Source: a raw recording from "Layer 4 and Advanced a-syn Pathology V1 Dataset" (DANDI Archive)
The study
Alpha-synuclein preformed fibrils, which seed Lewy-like aggregates, were injected into mouse primary visual cortex (V1). Neuronal calcium was imaged there in vivo, in layer 4 at 3-6 months and in Thy1-jRGECO1a mice at an advanced stage (11-13 months).

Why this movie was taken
It is one of many runs collected to follow neuronal activity, not chosen for its content. It is a spontaneous activity run (session 12mpi-spont01) from live Thy1-jRGECO1a mouse 1165, 12 months after injection; whether it received fibrils or was a control is not stated. Two-photon imaging shows jRGECO1a, a red calcium indicator in excitatory neurons that brightens when they fire and does not label aggregates. Left: fluorescence, fixed contrast. Right: same field, dF/F against each pixel's 30th percentile in this clip, 0% black to +25% white; fine speckle is noise, embossed edges are tissue motion. Raw frames 1210-1809 of 3000, at 10 Hz, are averaged in fours: 150 frames, 0.4 s apart, 0-59.6 s in clip time. Frames were rigidly aligned (shifts up to 7 px), smoothed in time and space, and downsized, so brief or faint events may be blurred. Bleaching is uncorrected. Scale is not recorded; orientation may be rotated or mirrored.

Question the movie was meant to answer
During a spontaneous run, does calcium fluorescence change in this V1 field, and if so where, when and for how long?

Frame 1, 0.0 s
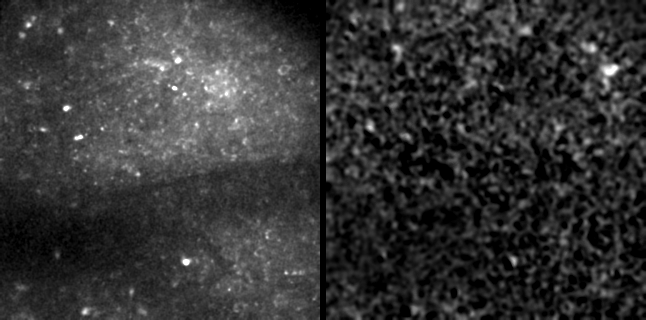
In this patch of mouse V1, excitatory neurons fire on their own, with no stimulus programmed. Each spike opens voltage-gated calcium channels, and calcium binding brightens jRGECO1a; pumps and buffers then clear the calcium, so a burst typically leaves a transient lasting from a few tenths of a second to seconds. The indicator fills cell bodies as well as the dendrites and axons of the neuropil, which probably supplies most of the diffuse, grainy glow here. The broad dark band is probably the shadow of an overlying blood vessel, where activity would be harder to detect. The compact, very bright spots need not be active neurons: in aged cortex they could be lipofuscin, or jRGECO1a accumulated in lysosomes, which is known for this indicator, including in Thy1-jRGECO1a mice (PMC4846379, PMC6181368).

The run asks which cells fire, when and for how long, in a mouse old enough for advanced synuclein pathology if it received fibrils, which is not stated.

At this moment most of the field is near baseline. The clear exception is a ring-shaped soma near the edge of the bright neuropil, its dim centre fitting a nucleus that excludes the indicator. Its calcium signal reaches about 25% or more at its peak, so it probably fired just before or as the clip began. Two weaker foci, one beside it and one in the outer upper field, may be other active cells or processes. The brightest static spots show no comparable rise.

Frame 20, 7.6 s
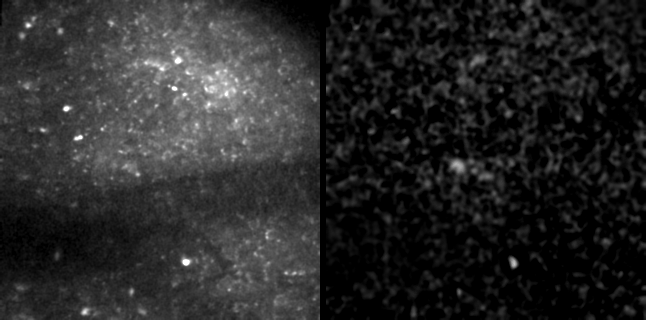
The neurons fire in short, scattered bouts, with different small groups active at different moments. The ring-shaped soma is already dimmer at 1.2 s and near baseline by 2.4 s, so its burst ended and calcium was cleared within about two seconds. From 4.8 to 5.2 s several separate foci, some soma-sized, rise together in the upper neuropil, over a weaker diffuse increase that hardly reaches the vessel shadow. Some lie where activity was seen at the start, including the ring cell's neighbour, the outer upper focus and, faintly, the ring cell itself, suggesting the same cells are recruited again. Most of this has gone by 6.4 s, which fits a brief, partly shared volley of synaptic input, though its source cannot be seen here. A small focus at the edge of the bright neuropil cluster runs later, brightening from 5.6 s, strongest at 6.4 s and gone by 7.2 s, so it is probably a cell or process firing on its own schedule.

Now a different focus, probably a soma, is raised beside the vessel shadow.

The broad rise at 1.2 to 1.6 s is less trustworthy: it extends into the vessel shadow, and embossed edges on the static spots show the tissue moved. The persistent sliver on the bright lower spot is probably also residual displacement, not firing.

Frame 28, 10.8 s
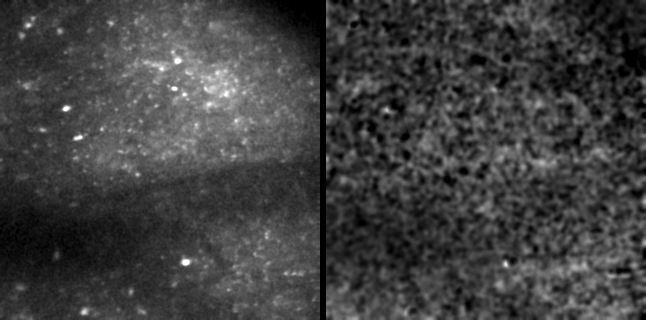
The neurons fire partly in relays and partly together. The cell beside the vessel shadow stays raised through 8.0 s and is back near baseline by 8.8 to 9.2 s. Meanwhile a second focus along the same margin appears at 8.0 s, is strongest at 8.4 s and has gone by 9.2 s. Around 8.4 s the ring cell's neighbour and other compact foci rise too, over a modest lift of the upper neuropil in still tissue, so this is probably another brief bout of shared input. A further focus, at the edge of the bright neuropil cluster, stays distinct from 8.8 to 10.4 s while its surroundings are quiet. It lies where the focus of 6.4 s was, so it probably fires repeatedly; it is clearly smaller than the ring-shaped soma and may be a process rather than a cell body.

By 10.4 to 10.8 s fluorescence rises across the field, even within the vessel shadow. Some of this could be a neuropil calcium increase, as arousal or movement often produces in V1. However, fine puncta blur and bright spots gain paired light and dark edges, so tissue displacement probably contributes much of it. The sliver on the lower spot switches sides, which supports the earlier reading of displacement rather than firing.

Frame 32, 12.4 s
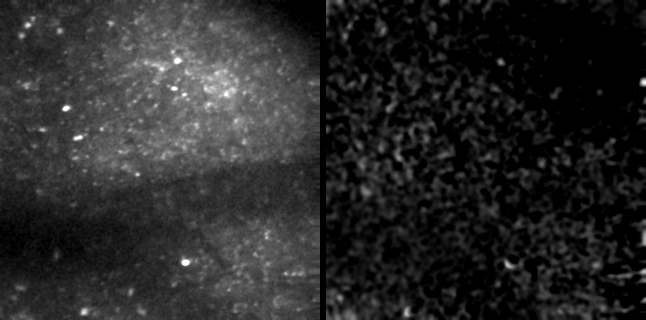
A neuron in the outer upper field fires a short burst while the tissue is still moving. Its soma-sized patch rises between 10.8 and 11.2 s, stays raised at 11.6 s, fades by 12.0 s and is near baseline by 12.4 s. It brightens as a whole, whereas the static spots nearby show paired light and dark edges, so calcium entry is more likely than sideways displacement; a change of focal plane is harder to exclude. A weaker focus just off the outer end of the bright streak rises at the same time but fades sooner, perhaps from shared input.

The field-wide rise meanwhile collapses, and the upper neuropil away from the vessel shadow falls to or below baseline by 12.4 s. Puncta smear at 11.6 to 12.0 s and sharpen again as the signal drops, strengthening the case that movement, probably including a focal shift, drove much of the broad change. Reduced neuropil firing, or more blood absorbing light after arousal, could contribute but cannot be separated here. The streaks at the field margin are probably alignment effects.

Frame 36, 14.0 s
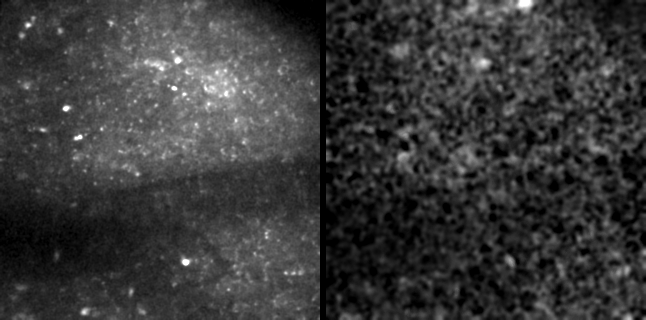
The neurons and neuropil return to baseline as the tissue settles, then a new, shared rise in calcium begins. Upper neuropil stays at or below baseline through 13.2 s, then recovers at 13.6 s just as the edge on the lower static spot and the streaks at the field margin largely vanish. That timing strengthens the reading that displacement, more than silenced neurons, caused the dip.

At 14.0 s the upper neuropil brightens, and a soma-sized focus beside the bright static spots rises out of it within about 0.4 s; a weaker patch lights up toward the outer field. The vessel-shadowed tissue rises less, and the static spots lack strong paired edges, so calcium entry is more credible here than during the 10.4 s rise. Shared excitatory input, perhaps with arousal, probably drives it, though a return to focus could add to the diffuse part. The focus at the very margin, already emerging at 13.6 s, could be a cell or an alignment effect.

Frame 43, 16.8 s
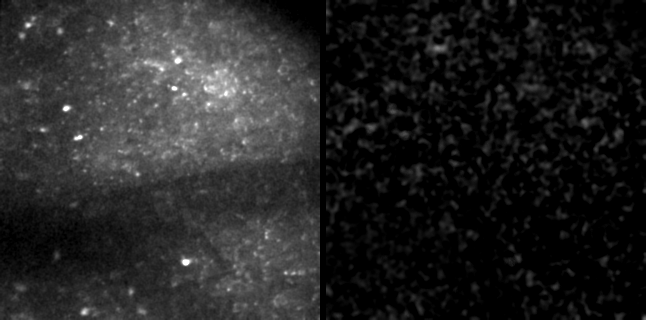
The neurons end their shared bout, and calcium returns to baseline within about two seconds. The soma-sized focus beside the bright static spots peaks at 14.4 s, is fading at 14.8 s and has gone by 15.2 s, which fits a single short burst followed by buffering and extrusion. The weaker diffuse rise in the upper neuropil is strongest around 14.4 to 14.8 s and then subsides, so this cell was probably driven strongly within a broader, modest wave of synaptic activity. The margin focus fades on a similar schedule, making a cell or process somewhat more plausible, though alignment effects remain possible there.

The small foci at 16.0 to 16.4 s are probably not new firing: they sit on the static spots, and suggest slight displacement. By 16.8 s they have gone and most of the field, including the vessel shadow, is at or below baseline. Neuropil quieting fits, but a focal shift could add to it. One faint upper patch is too weak to call a response.

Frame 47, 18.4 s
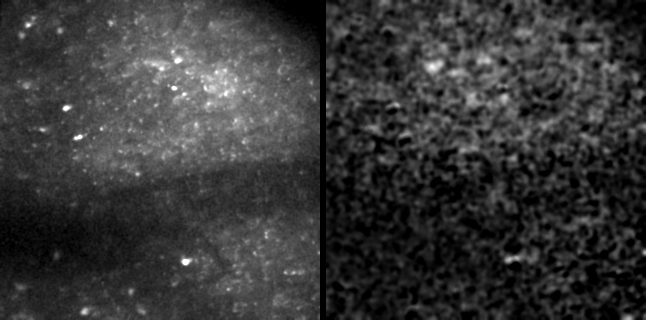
The neurons pass through a lull of roughly a second, then the upper neuropil begins another shared rise in calcium. Activity is lowest around 17.2 s and still weak at 17.6 s, and the faint upper patch of 16.8 s fades out without growing, so it remains unconvincing. At 18.0 s the upper neuropil lifts diffusely, and by 18.4 s it is clearly higher, while tissue in the vessel shadow rises less.

A soma-sized focus just beyond the outer end of the bright streak, the end away from the bright neuropil cluster, is just detectable at 18.0 s and strong at 18.4 s, so this is probably a neuron starting a burst within the wider synaptic wave. Weaker foci along the streak and near the static spots could be other cells or processes. The tissue is also shifting: paired edges return on the static spots, and the lower spot's signal changes shape, so a focal change probably adds to the diffuse rise. The discrete focus is the firmer evidence for firing.

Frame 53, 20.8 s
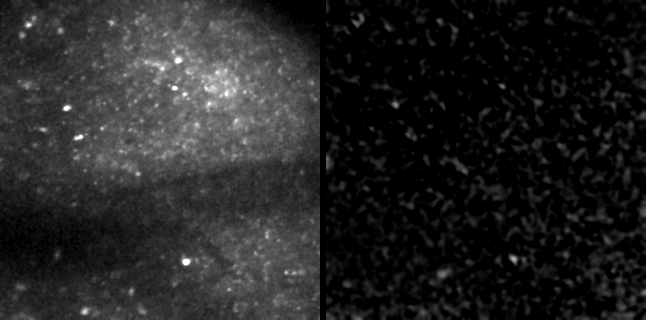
The neurons near the bright streak finish their burst, and activity passes to cells elsewhere. The cell beyond the streak's outer end stays raised at 18.8 s, when a second focus strengthens between it and the streak, but is near baseline by 19.2 to 19.6 s. The focus on the streak beside the static spots, active at 14.4 s, is raised again until about 20.0 s. The ring-shaped soma is weakly raised from 18.8 to 20.0 s, and another focus brightens in the outer upper field at 19.6 to 20.0 s, so these outlast their neighbour.

Beside the vessel shadow, calcium rises at 19.2 s; an adjoining focus joins at 19.6 s, dominates at 20.0 s and fades at 20.4 s. The second lies where the vessel-margin cell fired at 7.6 to 8.0 s. This is probably two neighbouring cells firing in turn, although displacement of one could mimic it. Two small foci at 20.0 to 20.4 s are more likely processes or puncta than full somata, but both sites were also raised at 8.4 s, which makes recurring calcium entry plausible.

By 20.8 s nearly everything drops to or below baseline within 0.4 s. That abrupt, field-wide loss fits a change of plane, perhaps back to rest, better than calcium clearance alone, so the last foci's end times are uncertain.

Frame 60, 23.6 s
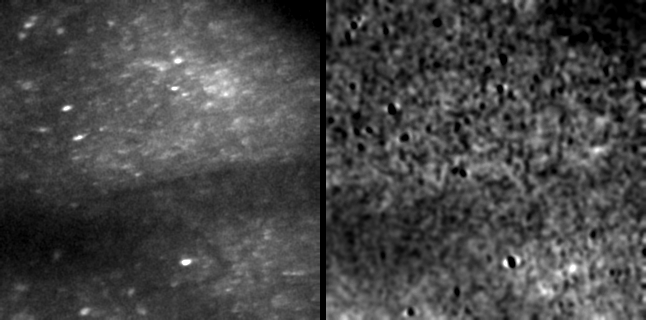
The neurons stay quiet for about two seconds, then fluorescence rises across the field as the tissue starts to move. From 21.2 to 21.6 s almost no soma-sized focus stands out, although fine puncta are sharp. This low level therefore probably reflects quiet neuropil in still tissue, and supports reading the 20.8 s drop as a return to the resting plane, perhaps with real quieting. The slight lift at 22.4 s barely exceeds the noise.

Puncta begin to smear along one axis at 22.8 s, before the clear rise at 23.2 s and its strengthening at 23.6 s. Static spots now have dark cores and bright flanks, as blurring spreads their light into surrounding tissue. Movement probably explains much of the rise, though arousal accompanying it could also drive neuropil calcium. Compact foci in the lower neuropil and just above the vessel shadow at 23.6 s could be firing cells, but need to outlast the motion.

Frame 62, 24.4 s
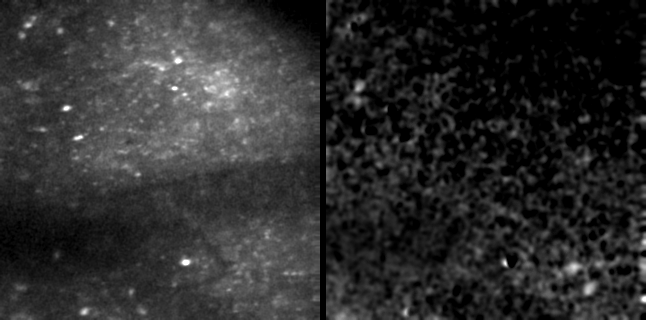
A few neurons hold or start bursts while the broad fluorescence rise collapses. The focus in the lower neuropil stays raised from 23.6 through 24.4 s, even as its surroundings dim and puncta sharpen. It has therefore outlasted the worst smearing, which makes sustained or repeated firing more credible. Its neighbour fades by 24.4 s, when another soma-sized focus appears nearby. At the same time a compact pair lights up in the outer upper field, over a dim, soma-like patch. The larger of the pair lies where a cell brightened at 11.2 to 11.6 s, also during movement, so this is probably the same neuron starting a second burst, but a single frame cannot exclude displacement. The focus above the vessel shadow loses its compact form by 24.0 s, so it remains unconvincing.

The upper neuropil dims first farthest from the vessel, then much of it falls to or below baseline by 24.4 s. This repeats the 12.4 s collapse, and probably reflects uneven displacement or refocusing more than calcium clearance; quieter neuropil or altered blood absorption could contribute. The lower static spot keeps a lopsided edge, so the tissue has not fully returned.

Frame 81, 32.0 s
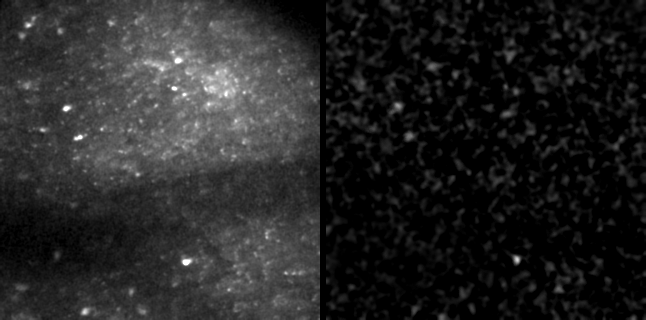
The neurons pass from a movement-linked episode into still tissue, where single cells again fire in turn. The outer upper cell peaks at 25.2 s, a third or so above baseline, while the upper neuropil around it is near baseline, which strengthens the case that it is firing; it is fading at 25.6 s and gone by 26.0 s. The two lower-neuropil foci stand out through 24.8 to 25.2 s. At 25.6 s fluorescence rises broadly, most in the lower neuropil, and engulfs them, so their end cannot be timed. Arc-shaped edges on the static spots mean displacement probably contributes to that rise, though arousal-driven synaptic input could too. By 26.8 s the diffuse signal has collapsed, with puncta still smeared.

At 28.0 s puncta are sharp and activity is low, a more reliable lull. A separate probable soma in the outer upper field, faintly active at the start of the clip, is raised from 29.2 to 30.0 s, with a faint curved streak in mid-neuropil that may be a dendrite. Both are gone by 30.8 s. At 30.4 s a focus appears at the vessel-shadow margin, beside or at the site active at 8.0 and 20.0 s, together with the small one at the edge of the bright neuropil cluster; both have faded by 31.2 s, which fits repeated firing. The remaining compact signals at 32.0 s sit mostly on static spots, so slight displacement is likelier than firing.

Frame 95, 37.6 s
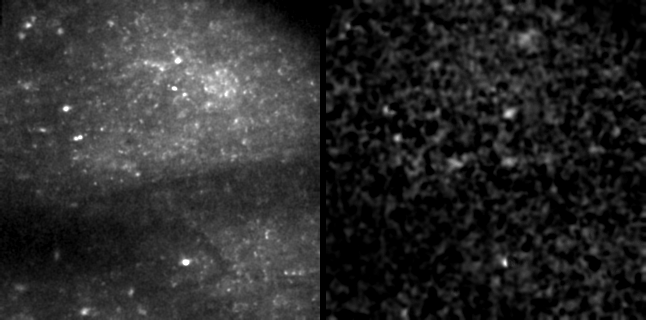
The neurons fire in brief bouts on either side of a lull, and several cells active earlier are recruited again. At 32.8 s the upper neuropil lifts slightly, with a focus beside the vessel-shadow margin and a weak pair near the outer edge of the bright neuropil. One of that pair, the ring-shaped soma active at the start, peaks at 33.2 to 33.6 s, is fading at 34.0 s and is near baseline by 34.4 s. The vessel-margin cell rises with it and has gone by 34.0 s, and weaker foci light up along the bright streak, while puncta stay sharp and the vessel shadow hardly changes. The ring cell therefore fires hardest within a modest shared bout, probably on common input.

At 35.6 s the upper neuropil is at its lowest; puncta have blurred slightly, so reduced synaptic activity is plausible but not certain. At 36.0 to 36.4 s the focus beyond the streak's outer end becomes the brightest in the field, in fairly still tissue, and fades by 36.8 s; the neuropil near the ring cell lifts with it. By 37.6 s a compact focus below the static spots, emerging since 37.2 s at a site active at 4.8 to 5.2 s, is clear over a faint, patchy diffuse rise. Two vessel-margin foci also appear, one at the 33.2 s site, suggesting a repeat. Small signals on the static spots indicate slight displacement, which could add to the diffuse rise.

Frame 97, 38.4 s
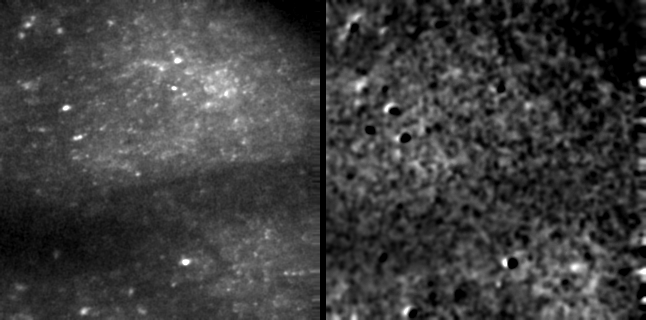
The neurons' brief bout ends as the tissue moves again, so little of the broad rise that follows can be credited to firing. At 37.6 s the compact focus below the static spots stands out, along with a weaker, broader patch toward the upper margin. By 38.0 s the compact focus is fading and by 38.4 s it no longer stands out, which fits a short burst, although displacement may have hastened its loss. The vessel-margin foci also merge into their surroundings.

Fluorescence rises within 0.4 s on both sides of the vessel shadow. Static spots gain paired edges at the same time, and fine puncta blur from 38.0 to 38.4 s while the corner beyond the ring-shaped soma remains below baseline. Displacement probably dominates, though movement-linked arousal could also raise neuropil calcium.

Two compact foci stand out of this rise at 38.4 s, in the lower neuropil and in the outer upper field. Both lie where cells brightened during the movement at 24 to 25 s, so they may be the same cells firing again, but they must outlast this movement to be convincing.

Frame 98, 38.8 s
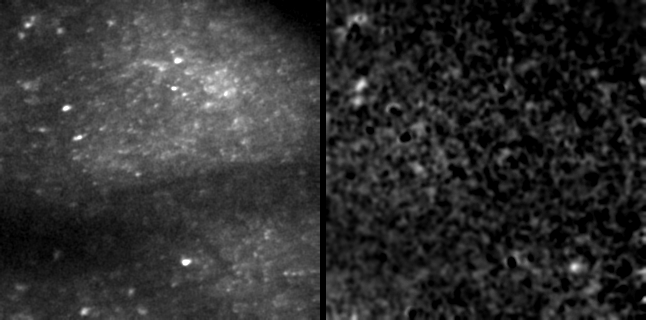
A neuron in the lower neuropil probably keeps its calcium raised as the broad fluorescence rise collapses. Its compact focus stays in the same place from 38.4 to 38.8 s while the neuropil around it dims. Over the same interval, the strong bright edge on the nearby static spot shrinks to a faint rim. The focus has no bright static spot beneath it, so sideways displacement is a poor explanation and the firing I was unsure of at 38.4 s is now more credible. Slow clearance after one burst would look the same as continued firing.

The diffuse signal falls within 0.4 s on both sides of the vessel shadow while puncta are still somewhat blurred, so displacement probably persists, and brief synaptic input that has now ended could also have contributed to the rise.

In the outer upper field, the soma-like cell seen at 11.2 and 25.2 s and its adjoining focus also stand out against the dimmer background. Their return during a third episode of movement makes recruitment by movement or arousal more plausible, although residual edges on nearby static spots and a recurring focal shift keep this uncertain.

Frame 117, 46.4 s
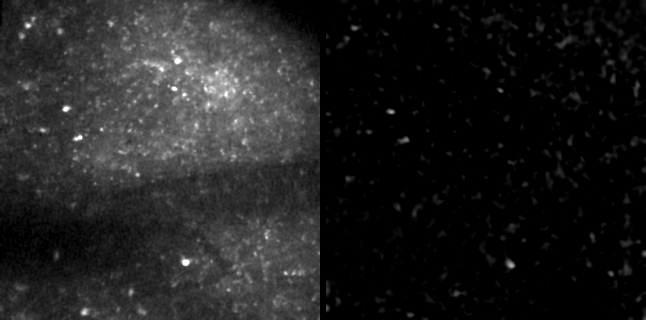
The neurons fire a run of separate bursts in fairly still tissue, recruit several cells together, then fall quiet. The lower-neuropil focus has gone by 40.0 s, ending its burst. The soma-like cell in the outer upper field and its companion outlast it, the companion peaking at 40.4 s with puncta sharp, so I now trust them more as active cells; both have faded by 41.2 s. A mid-neuropil focus is brightest from 40.4 to 41.2 s and gone by 42.4 s; it overlaps the curved streak of 29.6 s, so it may be a dendrite. The focus on the bright streak is raised from 41.6 to 42.8 s, within a diffuse lift of the upper neuropil that has lasted since 40.4 s.

At 44.0 s several soma-sized foci are raised together. The ring-shaped soma and a cell in the outer upper field are strongest, peaking together at 44.4 s, as both had been raised at the start of the clip. Puncta are sharp and the vessel shadow changes little, so shared synaptic drive is likelier than displacement. By 45.2 s these foci have gone, and activity remains low at 46.4 s. The surviving specks sit mostly on static spots, so a slight shift explains them better than firing.

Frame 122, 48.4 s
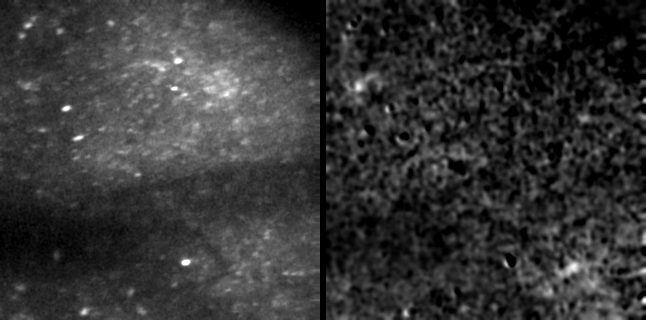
The neurons' lull ends as the tissue starts to move, and a few cells probably begin bursts within a broad rise that movement largely explains. Activity stays low to 46.8 s; fluorescence lifts weakly at 47.2 s as puncta begin to blur, then spreads into the vessel shadow by 48.4 s. Static spots first gain a bright edge on one side, then dark cores, so displacement followed by blurring or defocus fits better than calcium entry. Movement-linked arousal could still raise neuropil calcium.

The lower neuropil brightens more than its surroundings from 48.0 s, and a compact focus there sharpens by 48.4 s, at the site raised at 24.0 and 38.8 s. In the outer upper field, a focus appears at 48.4 s over a dim, soma-like patch, at the site raised at 11.2, 25.2 and 38.4 s. The recurrence suggests that these cells' firing may be tied to movement or arousal, but recurring displacement, especially in depth, could also brighten the same places. Both need to outlast the motion.

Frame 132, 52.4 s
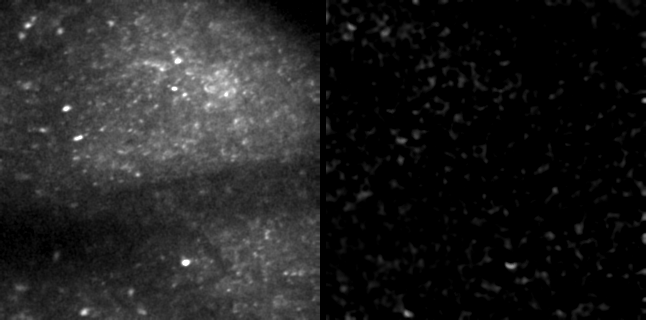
A neuron in the outer upper field completes a clear burst during this movement episode. Its soma-sized focus strengthens by 48.8 s, peaks at 49.2 s and stays bright and compact at 49.6 s while the upper neuropil around it collapses, then fades by 50.4 s and is gone by 51.2 s. It has outlasted the worst motion, so firing followed by calcium clearance is now much likelier than displacement. It has now brightened in four movement episodes, near 11.2, 25.2, 38.4 and 49.2 s, so recruitment by movement or arousal is plausible, though a repeated focal shift is not excluded.

The lower-neuropil focus is less certain: it persists at 49.2 s but is lost in a diffuse rise by 49.6 s. That regional rise fades by 50.4 s, and could combine synaptic input with uneven displacement.

A different focus, soma-sized, between the bright streak and the neuropil cluster rises at 50.4 s, peaks at 50.8 s and is fading at 51.2 s. It is probably another cell firing a short burst, although puncta blur a little at its peak.

Fluorescence lifts again at 51.2 to 51.6 s, but paired edges return on the static spots, so movement probably dominates. By 52.4 s puncta are sharper and nearly all tissue is at or below baseline, fitting quiet neuropil near its resting plane.

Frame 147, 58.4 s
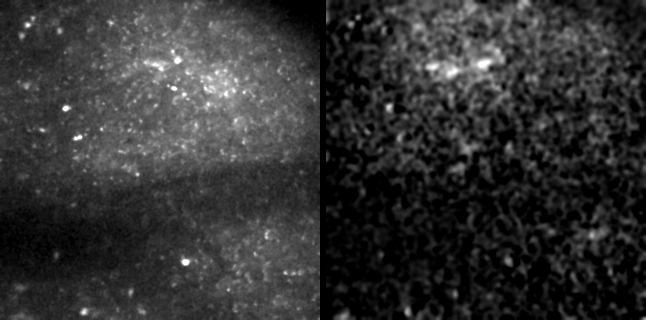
The neurons along the bright streak fire in two bouts about three seconds apart, with a lull between them. Activity is low through 54.4 s; a weak lift at 53.2 to 53.6 s crosses the vessel shadow on one side of the field, so a small displacement or focal shift is as likely as firing. At 54.8 to 55.2 s two compact foci rise in line with the streak, one on it and one beyond its outer end, over a modest upper-neuropil increase; they are gone by 56.4 s, after a brief movement blurs the puncta at 56.0 s. Neuropil lifts faintly at 57.6 s, and by 58.4 s both sites are bright again, with a third focus between them.

The two sites also rose together at 33.2 and 42.0 s, so a local group sharing recurrent or common input is plausible, although the alignment could also mean dendritic segments rather than separate somata. At 36.0 s the outer site brightened without the one on the streak, which argues for at least partly independent units. At 58.4 s puncta are sharp, the static spots lack strong paired edges and the vessel shadow rises little, so calcium entry is the better explanation. Refocusing could still add to the diffuse rise, and to the focus lying on the streak itself.

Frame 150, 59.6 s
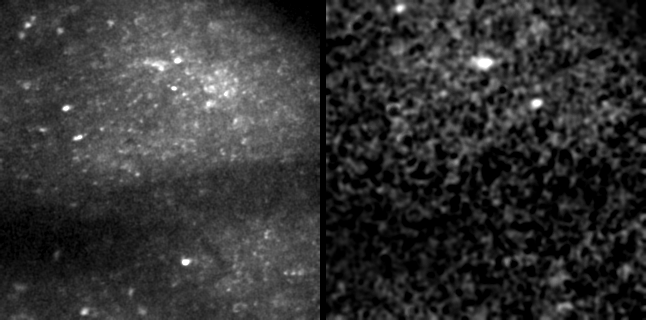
The neurons along the bright streak stop acting together: two fall quiet while the third keeps its calcium high. The outer two foci fade into the diffuse signal by 58.8 s and are indistinct by 59.2 s, which fits short bursts. The focus on the streak instead strengthens and stays bright through 59.6 s, so it probably fires longer or repeatedly. These different time courses weaken the idea that all three are segments of one dendrite, though separate compartments remain possible.

Upper neuropil peaks around 58.8 s and then subsides, while the vessel shadow barely changes, as a brief wave of shared input might. Static spots gain paired edges at 59.2 s, but the streak focus was already growing and holds its place, so displacement is a poor main explanation.

At 59.6 s a compact focus brightens within 0.4 s at the edge of the bright neuropil cluster. It lies at the site raised at 6.4, 10.0 and 30.4 s, so it is probably the same small cell or process firing again. The upper-margin focus could still be an alignment effect. The clip ends before the streak focus or this one can be timed.

